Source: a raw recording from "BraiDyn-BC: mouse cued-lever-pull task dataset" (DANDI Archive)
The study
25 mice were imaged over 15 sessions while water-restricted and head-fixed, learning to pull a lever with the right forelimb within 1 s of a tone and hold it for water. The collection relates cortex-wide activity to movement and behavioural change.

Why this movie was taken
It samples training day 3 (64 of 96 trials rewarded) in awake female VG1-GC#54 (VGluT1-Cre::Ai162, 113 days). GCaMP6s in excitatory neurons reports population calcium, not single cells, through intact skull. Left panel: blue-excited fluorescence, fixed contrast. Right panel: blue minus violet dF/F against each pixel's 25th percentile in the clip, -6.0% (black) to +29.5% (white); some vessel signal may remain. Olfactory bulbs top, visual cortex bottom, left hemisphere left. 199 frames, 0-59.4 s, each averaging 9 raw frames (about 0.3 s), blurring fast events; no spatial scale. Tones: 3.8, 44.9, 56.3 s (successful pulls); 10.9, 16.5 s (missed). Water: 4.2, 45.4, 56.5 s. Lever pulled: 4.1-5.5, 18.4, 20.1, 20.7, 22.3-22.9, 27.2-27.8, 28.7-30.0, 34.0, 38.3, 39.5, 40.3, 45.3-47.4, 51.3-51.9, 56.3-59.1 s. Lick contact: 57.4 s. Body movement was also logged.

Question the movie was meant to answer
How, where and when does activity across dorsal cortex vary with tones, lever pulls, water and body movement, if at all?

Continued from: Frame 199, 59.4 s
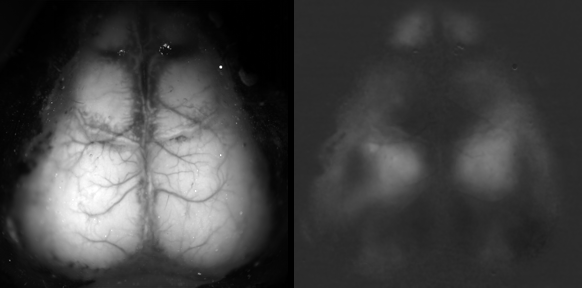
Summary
Excitatory neurons of the dorsal cortex moved between quiet, brief shared bursts and regional states. GCaMP6s pooled their calcium within each area, with slow decay and possible vascular residue. From a low state at 0.0 s, nearly all cortex activated by 1.8 s and was near baseline by 2.4 s, before any tone or pull. Similar bursts, mostly frontal and visual with weaker limb areas, came at 20.4-20.7, 22.5, 26.1, 27.3, 33.0, 35.1-37.2 and 43.5 s, with more posterior ones at 15.0, 42.6, 44.7, 51.0 and 54.9 s. Some fell on pulls (20.7, 22.5, 27.3 s), but many came with no event and low body load.

In the other main state, limb somatosensory cortex rose on both sides, often with the olfactory bulbs, while frontal cortex fell. It appeared around pulls (4.8-7.5, 18.6, 29.1-30.6, 39.6, 45.9-47.1, 57.0-59.4 s) but also after missed tones (12.0, 17.4 s). Visual activity followed several limb episodes. The final frame shows compact, nearly symmetrical limb activity with active bulbs and quiet frontal cortex, 0.3 s after release.

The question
The movie answers partly. Limb cortex varied most clearly with body movement: its 2 s averages rose with the logged load (rank correlation 0.67), and load was 2.3-2.6 times the session mean during the pulls near 4, 29, 39 and 47 s. Limb cortex also rose within about a second of all five tones, rewarded or missed, more than chance alignment would give, so a tone-linked response is likely; it may be movement started by the tone rather than hearing, since 2 s load averages cannot order them. It was left-biased after both missed tones and, at some stage, in all three rewarded pulls, though the 45.3 s pull began right-biased. The uncued bouts near 22, 29, 39 and 52 s were close to symmetrical overall. Crossed input from a moved or readied right forelimb would fit. Pulls alone met varied states: frontal-visual activity near 22.3 and 27.2 s, only modest limb signals near 34 s. Tones met changing states (16.2, 44.7, 55.8 s), and water gave no separable response. Five tones and 0.3 s averaging limit all of this.

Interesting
Limb cortex often rose with the olfactory bulbs while frontal cortex sank (30.6, 41.4 s; frontal merely quiet at 59.4 s). This probably marks bouts of movement with sniffing. The recurrence and its link to load are fairly certain, the sniffing and the frontal fall are not; record breathing and limb video, and measure the frontal trough with a haemodynamic control or electrodes.

Shared bursts recurred about once per second at 35.1-37.2 s and again at 42.6-44.7 s, and relatively spared limb cortex, whose paired troughs preceded the bursts at 15.0, 26.1 and 54.9 s. Load was low around many of them (0.3-0.6 at 1.8, 15.0, 43.5, 54.9 s), unlike three other awake clips of this collection, where whole-cortex peaks rose with load (rank correlations 0.65-0.71; here -0.29). A drowsy wave is therefore likelier than body movement, with moderate confidence; arousal or facial movement remains possible. Pupil, EEG, face video and unaveraged frames could separate them.

Right visual cortex rose at 37.8 s while the left faded, and stayed raised alone at 44.4 s. Left visual cortex instead led after both missed tones (11.1, 17.1 s). Local firing is likely, at least at 37.8 s; eye movement, one-sided visual input or callosal spread is a guess. Eye tracking, darkness and callosal silencing would test these.

